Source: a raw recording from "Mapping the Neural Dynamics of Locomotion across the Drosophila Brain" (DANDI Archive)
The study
The authors use volumetric two-photon imaging of the whole brain in head-fixed adult female Drosophila, free to walk or rest on a tracked ball, to ask how neural activity relates to walking.

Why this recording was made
It is one of many 30 min recordings of spontaneous behaviour; no stimulus is listed. The fly is 3-4 days old, with GCaMP6f in all neurons (nSyb-Gal4; brighter means more calcium). Top left: raw fluorescence averaged through depth, not motion corrected (1.97 µm per pixel, this panel only). Other panels: simultaneous atlas-aligned, motion-corrected, high-pass filtered, z-scored activity in anterior (top right), middle (bottom left) and posterior (bottom right) slabs, black z=-0.07, white +0.21. Dorsal is up, optic lobes at the sides; the picture may be mirrored. The excerpt has 152 volumes, about 0.53 s apart (0-80.33 s), from a stretch with much ball movement. Depth averaging and smoothing (3.5 px, 3 frames) hide single neurons and blur timing; fine mottling is photon noise. Ball record (2 s means): forward velocity stays near zero or slightly backward (-2.0 to 0.8 mm/s); turning comes in bouts, fastest at 32-34 s (129 degrees/s), with little movement at 70-78 s, then turning at 78-80 s.

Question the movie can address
Does activity differ between movement and rest, and if so where and when?

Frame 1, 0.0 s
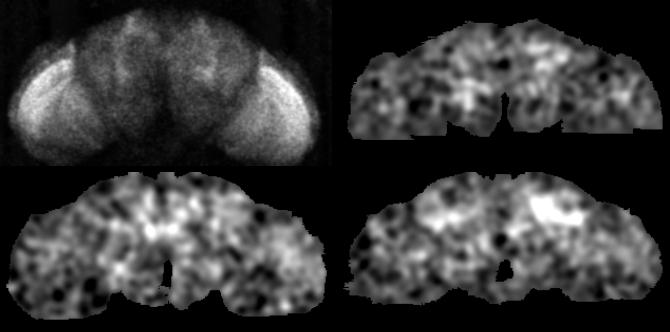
The fly's brain is a network of roughly 100,000 or more neurons: the lateral optic lobes process vision, and the central brain combines sensory input, internal state and motor commands, which descending neurons carry to leg circuits in the nerve cord. Walking also feeds back to the brain through ascending and motor-related signals. When neurons fire, calcium enters and GCaMP6f brightens; because it is expressed in all neurons, each patch sums many cells' neurites, and the indicator decays over a fraction of a second or more, outlasting the spikes. In other recordings walking raises activity across much of the brain, and turning recruits some regions, such as the inferior posterior slope, unequally on the two sides [PMC10168698]. This movie asks whether such signals follow this fly's turning bouts, since it barely walks forward.

At the start, the fly is turning (81 degrees/s averaged over the first 2 s) and activity is widespread but uneven. The posterior dorsolateral brain is strongly active on both sides, more so in one hemisphere, where the active band curves below a less active area, probably near the mushroom body calyx. Anterior ventromedial neuropil and neuropil beside the esophagus are more active in the other hemisphere, and patches near the midline in the middle slab are active too. These asymmetries could accompany the turn, but its direction is not recorded. The raw optic lobes' brightness mainly reflects resting fluorescence and dense neuropil, not necessarily high firing.

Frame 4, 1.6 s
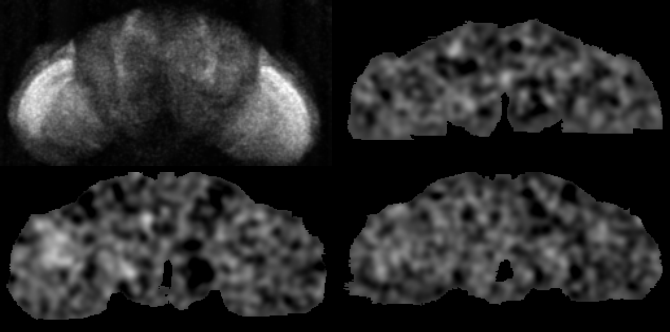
The posterior dorsolateral neurons end a shared burst of activity within the 2 s in which the fly turns (81 degrees/s averaged over 0-2 s). Their GCaMP6f signal stays strong on both sides at 0.5 s, weakens sharply by 1.1 s and is lost in the background by 1.6 s; the hemisphere that was more active falls further, to slightly below its baseline. The patches near the midline fade too. The decline fits the end of a turn, though a 2 s mean cannot show when the ball stopped. It probably combines reduced firing with calcium clearance and indicator decay; three-frame smoothing means the firing may have stopped more abruptly.

Activity does not fall everywhere. In the middle slab, neuropil beside the esophagus brightens on one side, then dims by 1.6 s but stays active, while its counterpart across the midline drops well below its baseline. The optic lobe on the active side holds its level as the other lobe falls. This opposition could reflect the recent turn's command or feedback, or a bias that outlasts it; in-plane brain movement is very small, though movement in depth is not excluded.

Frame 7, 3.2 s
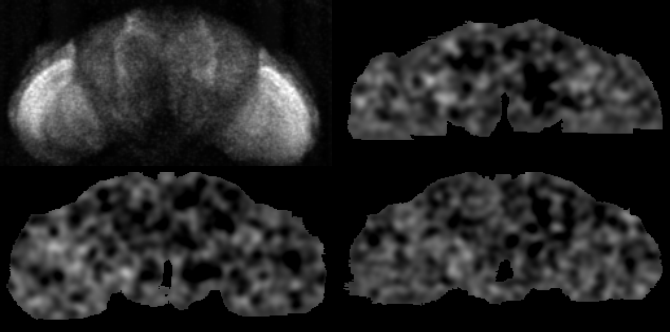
The fly has almost stopped turning (3 degrees/s averaged over 2-4 s), yet activity in the central brain becomes more lopsided. In the hemisphere opposite the active optic lobe, anterior neuropil beside the midline falls below its baseline: scattered low spots at 1.6 s merge by 2.7 s into one low area that persists at 3.2 s. Low patches also spread in the posterior slab on that side, and the trough beside the esophagus in the middle slab persists, though it changes shape. The deficit therefore spans much of that hemisphere's depth. The dorsal middle slab weakens on both sides.

Fewer neurons are probably firing there, through inhibition or loss of excitatory drive, while calcium clears over about a second. GCaMP6f cannot separate these causes, and high-pass filtering can exaggerate a dip after earlier activity. The opposite optic lobe stays active through 2.7 s, then fades by 3.2 s while the central deficit continues, so the two signals are not simply mirror images of one drive. The general fall fits the loss of movement-related drive; the left-right difference does not need an ongoing turn, and could be an after-effect of the last one or a bias held at rest.

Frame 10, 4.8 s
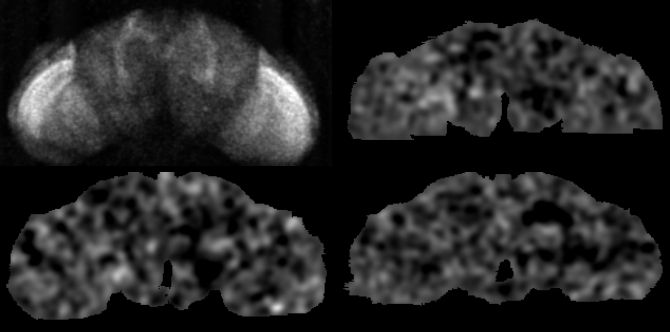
The left-right imbalance continues while the fly is still nearly at rest (3 degrees/s to 4 s, then a 2 s mean of 16), but the neurons carrying it change. In the hemisphere with the low signal, anterior neuropil beside the midline partly recovers dorsally: its single low area breaks up by 3.7 s, and by 4.8 s the remaining low patches lie mostly ventrally. The trough beside the esophagus in the middle slab persists, so these regions do not simply share one time course. Posterior dorsal neuropil on the same side drops further, its scattered low spots merging into an arch by 4.8 s, perhaps near the mushroom body calyx.

Across the midline, ventral neuropil lateral to the esophagus stays active throughout, and anterior ventrolateral neuropil strengthens from 4.3 s. Sustained input to one hemisphere, with reduced drive or inhibition in the other, could produce this pattern. It lasts over a second and in-plane brain movement is very small, so photon noise or sideways motion is unlikely to explain it. Because it is held through a pause, it is not simply the signal of a turn in progress; a lasting bias is possible. In other work a steering neuron still responds to one-sided odor when the fly stands still [PMC12279373].

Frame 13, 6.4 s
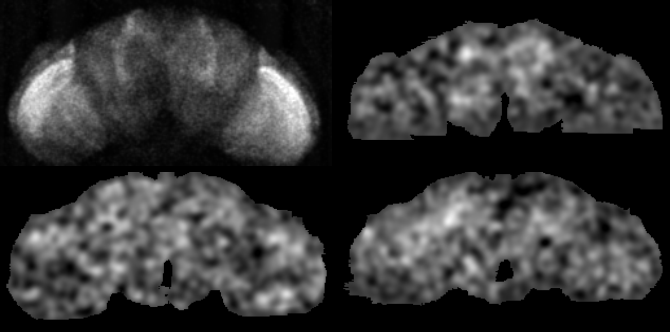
The central brain moves from a one-sided deficit to a broad rise in activity on both sides as turning resumes: ball rotation averages 16 degrees/s over 4-6 s, then 101 over 6-8 s. Recovery begins by 5.3 s, when the already active hemisphere leads: neuropil beside its esophagus and its anterior ventromedial region strengthen first, peaking by about 5.9 s. On the other side the posterior dorsal arch of low signal shrinks, and the trough beside the esophagus mostly fills by 5.9 s and is above baseline by 6.4 s. By 5.9 s anterior medial and dorsal middle neuropil are active in both hemispheres. The posterior dorsolateral neurons join more slowly and unequally, forming a strong band by 6.4 s mainly in the hemisphere opposite the earlier deficit, while a patch near the dorsal midline falls low.

So many regions rising within about a second suggests shared drive, most simply a movement-related signal, though arousal could rise with it. Rebound from the preceding low is possible, and high-pass filtering could exaggerate it. Smoothing and 2 s ball averages cannot show whether the rise leads the turn or follows its first moments.

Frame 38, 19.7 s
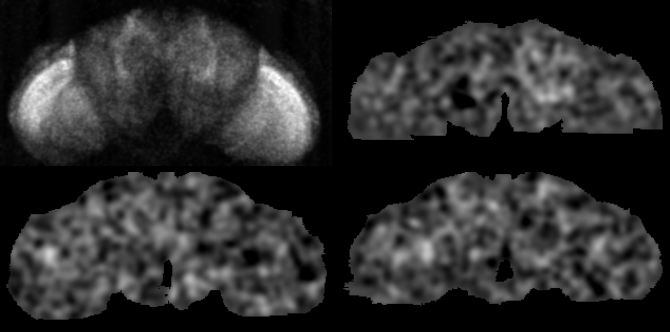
Shared activity rises and falls with turning, while a mirror pair of anterior regions flanking the midline enters opposite states and holds them after the fly stops. The posterior dorsolateral neurons peak at 8.0 s, at the end of a 101 degrees/s bout, sink by 11.2 s as rotation drops to 2 degrees/s, and surge again at 13.3 s in a 93 degrees/s bout. During that bout, at 13.3-13.8 s, one ventromedial region brightens strongly and its counterpart falls, staying very low from 14.4 s. The opposition is clearest at 16.0-17.0 s, when the active focus stands out against a quieter brain and the ball is almost still (1-5 degrees/s over 14-18 s). The low member is opposite the earlier anterior deficit, which argues against a fixed bias.

The pair probably lies in or near the lateral accessory lobes, premotor centres linked to steering. In other work, silkmoth descending neurons of these lobes can hold one of two firing states [PMC4917559], and a fly steering neuron still responds to one-sided odor at rest [PMC12279373]. Reciprocal inhibition or opposite inputs could sustain the state, which outlasts the turn that accompanied its start.

The optic lobe beside the active focus dips, and posterior dorsal neuropil falls on both sides by 18.1 s. A weaker general recovery at 19.2-19.7 s accompanies slower turning (27 degrees/s over 18-20 s); the focus becomes diffuse, and its low partner shrinks but persists. High-pass filtering may deepen these dips.

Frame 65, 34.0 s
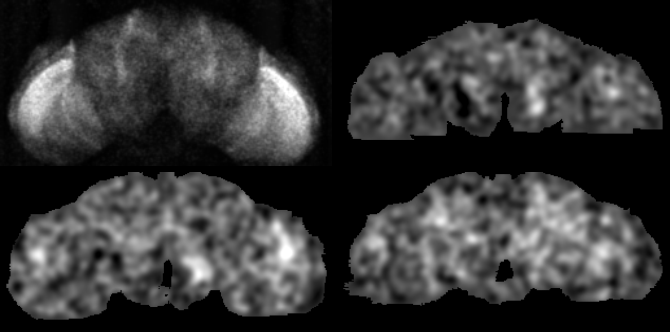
The central brain cycles twice between a low at rest and a broad surge with turning, the second surge coinciding with the fly's fastest recorded turn. At 22-23.5 s, with rotation at 2-3 degrees/s, the active anterior focus has faded and posterior dorsal neuropil is low on both sides. At 25.0-26.6 s the posterior dorsolateral neurons surge almost equally in the two hemispheres as the fly turns (64, then 36 degrees/s). From 27.7 s the GCaMP6f signal sinks again as rotation falls to 2-11 degrees/s, with posterior dorsal neuropil lowest at 30.9 s. The optic lobes stay active until about 29.5 s and sink only slightly below baseline at 30.9 s, which argues against uniform signal loss.

The anterior member that was already low stays below baseline through the first surge, so shared drive does not reset it. Both members are low by 29.3-29.8 s, so strict mutual inhibition cannot explain their behaviour alone.

At 31.9-32.5 s activity recovers on both sides, and the same anterior ventromedial region as in the earlier episode brightens together with neuropil beside the esophagus on its side. The counterpart only briefly reaches baseline and is low again by 33-34 s. Over 32-34 s the fly turns at 129 degrees/s while moving backward at 2 mm/s. This strengthens a link between lateralized premotor activity and turning, but the direction is not recorded, and smoothing and 2 s ball averages leave command and feedback indistinguishable.

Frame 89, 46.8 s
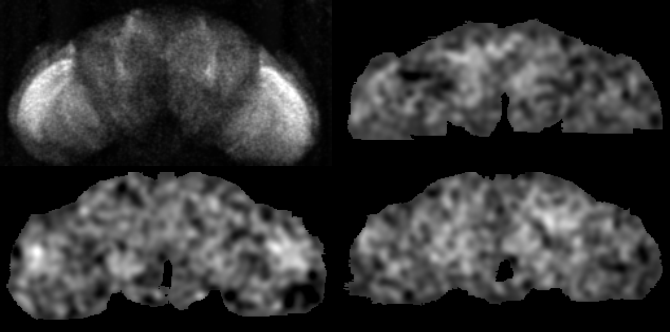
The anterior premotor pair reverses sides at the start of a new turning bout. Through the pause at 36-38 s (1 degree/s), the member active in the fast turn stays active to about 37 s while posterior neuropil falls and its partner remains low, so the lopsided state again outlasts the turn. As turning resumes (67, then 52 degrees/s over 38-42 s), the formerly low member rises by 39.4 s and dominates at 39.9-41.0 s, together with neuropil beside the esophagus on the same side. The two regions therefore probably share a lateralized drive, and the flip argues against a fixed side bias. If they encode turn direction, this bout should go the opposite way, but turning speed is recorded without direction. The posterior dorsolateral neurons remain stronger in the same hemisphere as before, so their asymmetry does not follow the pair.

The broad activity then collapses to a shared low by 43.6 s, as rotation drops to 1 degree/s over 42-44 s. The anterior focus survives as a compact spot through about 43 s and stays weakly above baseline to the next rise, while its counterpart is low to 44.7 s: the opposition persists through this pause too. Turning returns at 71-80 degrees/s over 44-48 s. One optic lobe rises by 45.2 s, posterior dorsal neuropil by 45.8 s, and by 46.8 s anterior medial activity is broad and nearly balanced, as expected if movement-related drive has returned.

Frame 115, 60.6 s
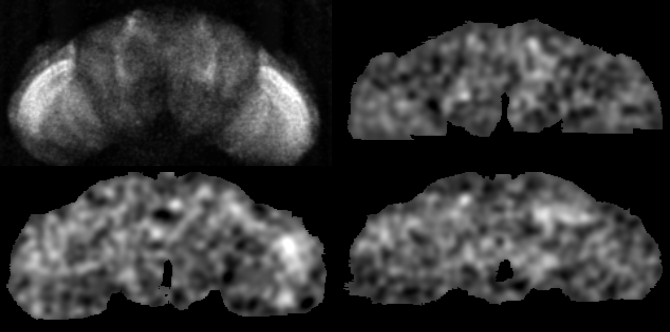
The central brain again falls when the fly pauses and recovers when it turns, but one anterior premotor region builds up activity during a pause. After the turning of 44-48 s, rotation drops to 3-4 degrees/s over 48-52 s and posterior activity fades. In that pause one anterior ventromedial focus strengthens steadily from about 49.5 s to a peak near 51.6-52.1 s, while its partner declines, and one optic lobe also stays active to about 50.5 s. The focus stays high as turning resumes (47, then 78 degrees/s over 52-56 s). It could carry a steering bias or preparation for the coming turn, though with 2 s ball means the order near 52 s is uncertain and leg movements on a still ball are not excluded.

The posterior dorsolateral neurons join only at 53.7-54.8 s, strongly in both hemispheres, so their usual one-sided bias is not fixed. They weaken by 55.3 s, and by 57.5-58.5 s most of the central brain is low, after rotation drops to 5 degrees/s over 56-58 s. The anterior pair falls unequally: one member drops from 55.3 s and forms a large trough, while its partner becomes a smaller low spot by 57.5-58.5 s. This argues against simple mutual inhibition and suggests lost shared drive with a lateralized component on top.

Recovery starts by 59.1-59.6 s in neuropil beside the esophagus, one optic lobe and anterior medial neuropil; the posterior dorsolateral band follows by 60.1-60.6 s, again stronger in its usual hemisphere. Turning is back at 44-64 degrees/s over 58-62 s, so the repeated sequence follows movement bouts.

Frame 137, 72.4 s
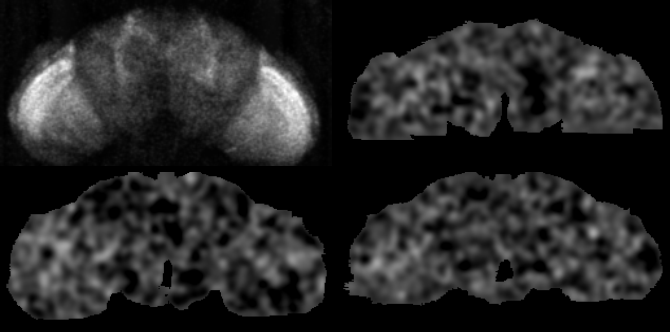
The central brain goes through another low and surge, both matching the ball record, then quiets as the fly enters its longest stretch of little movement. After turning ends near 62 s, rotation stays at 1-2 degrees/s over 62-66 s and activity sinks, until by 67.0 s GCaMP6f is low across both posterior dorsal hemispheres. Turning then resumes (39, then 70 degrees/s over 66-70 s). Anterior activity returns first: one anterior ventromedial site, nearer the midline than the earlier pair, brightens at 68.1-68.6 s, and by 68.6-69.2 s much of the central brain and both optic lobes are active. The surge has weakened by 70.2 s and is largely gone by 72.4 s, as expected if movement-related drive falls (4, then 2 degrees/s) and calcium clears. Posterior dorsal neuropil is still low at 67.0 s, within a 2 s mean that includes movement, so its rise may lag the start of turning; high-pass filtering also obscures sustained levels.

The decline is lopsided. Posterior dorsolateral neurons lead in their usual hemisphere at 68.6-69.2 s, but the lateral part of the other side stays active longer, through 71.3 s, reversing the bias. The anterior site that brightened at 68.1 s becomes part of a trough by 72.4 s, so lateralized differences can persist with little movement and need not signal an ongoing turn.

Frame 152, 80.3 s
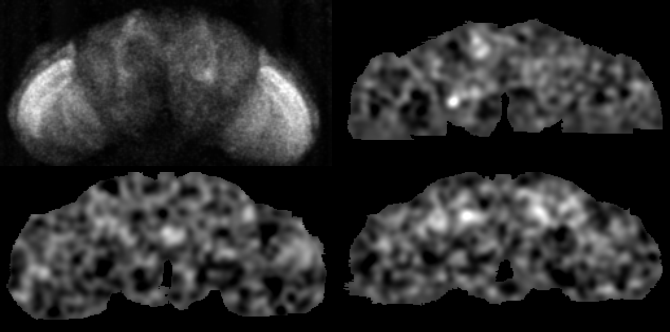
The central brain stays quiet through the little-movement stretch (1-2 degrees/s over 72-78 s), then becomes strongly active as turning resumes at 78-80 s (81 degrees/s). Posterior dorsal neuropil falls low on both sides by 73.4 s, and low patches remain widespread there and in the middle slab through 77.7 s. The anterior trough switches hemispheres by 75.0-76.6 s, though both members are now below baseline, so lateralized activity can change even with little movement.

Anterior neuropil recovers first, by 78.7-79.3 s, while posterior dorsal neuropil is still low at 78.7 s. By 79.8-80.3 s the posterior dorsolateral neurons are strongly active on both sides, joined by a patch above the esophagus near the midline, perhaps in the central complex. In one hemisphere, a compact anterior ventral focus and a dorsal medial patch also brighten.

This fits renewed movement-related drive, but arousal or sensory feedback could contribute, slabs are scanned at slightly different moments, and processing at the recording's end may exaggerate the rise. Overall, broad activity differs consistently between movement and rest: earlier surges also fell in turning bouts and earlier lows in pauses. The anterior left-right imbalance does not follow that rule, since it repeatedly outlasted a turn.

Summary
The fly's central brain combines sensory input and internal state into commands that descending neurons carry to leg circuits, and movement feeds back. GCaMP6f reports the summed calcium of many neurons per patch. Activity alternated between broad surges with turning and shared lows in pauses. The posterior dorsolateral neurons show this best: they burst near 0, 8, 13, 26, 34, 40, 47, 54, 60, 69 and 80 s, each burst lasting roughly one to four seconds, and every one falls in or at the end of a turning bout. Most of the central brain was low around 22-23, 30.9, 43.6, 57.5-58.5, 63-67 and 73-78 s, during or just after slow or absent rotation.

On these shared swings rode lateralized activity with its own timing. An anterior ventromedial pair, probably near the lateral accessory lobes, took opposite states during the turn at 13-14 s; one member then stayed below baseline almost without break to about 38 s, and the pair reversed by 39.4-39.9 s as a new bout began. The imbalance was held in pauses at 14-18, 36-38 and 42-44 s, and one member built up activity in the pause at 50-52 s. Both members also fell together at times, so shared drive contributes.

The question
Yes. Activity was higher during turning than in pauses in the anterior, middle and posterior slabs (correlation of 2 s slab means with turning speed 0.73-0.83), and three other flies' recordings show a similar relation (0.65-0.81). Dorsal anterior and middle neuropil and the posterior dorsolateral neurons follow it closely; the anterior ventromedial pair and one optic lobe follow it less. Rises come within the same 2 s as a bout or near its start, and falls follow within a few seconds of its end. Dorsal anterior activity tends to precede posterior activity by up to about half a second, though slabs are scanned at different moments. The fly barely walked forward, so this concerns turning. Ball averages, smoothing and high-pass filtering hide whether activity leads or follows movement and obscure sustained differences, and correlation cannot separate command, feedback and arousal.

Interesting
1. The posterior dorsolateral bursts, about 5-13 s apart, follow the spacing of the turning bouts. In other work walking raises activity brain-wide, mostly at or after its onset [PMC10168698]. I am confident of the coupling, not of its direction. Test by aligning unfiltered signals to full-rate ball data, and by targeted GCaMP to identify the cells.

2. The anterior pair holds a left-right imbalance through pauses, and one member strengthens at 49.5-52 s around or before a bout. It could carry a steering bias as well as executed turns; silkmoth lateral accessory lobes hold such states [PMC4917559], and a fly steering neuron still responds to one-sided odor at rest [PMC12279373]. A similarly placed pair is strongly one-sided in at least one other fly's recording. I am confident of the persistence, unsure of its meaning. Test with signed rotation, leg video and unilateral silencing.

3. Optic lobe activity partly separates from the central brain: it falls less at 30.9 s, one lobe stays active in the pause near 49-50 s and is among the first regions to recover at 59.6 s, with no listed stimulus. Self-motion signals or visual input could contribute. In-plane brain movement is very small, but movement in depth remains possible. Test in darkness, with a calcium-insensitive fluorophore imaged alongside.

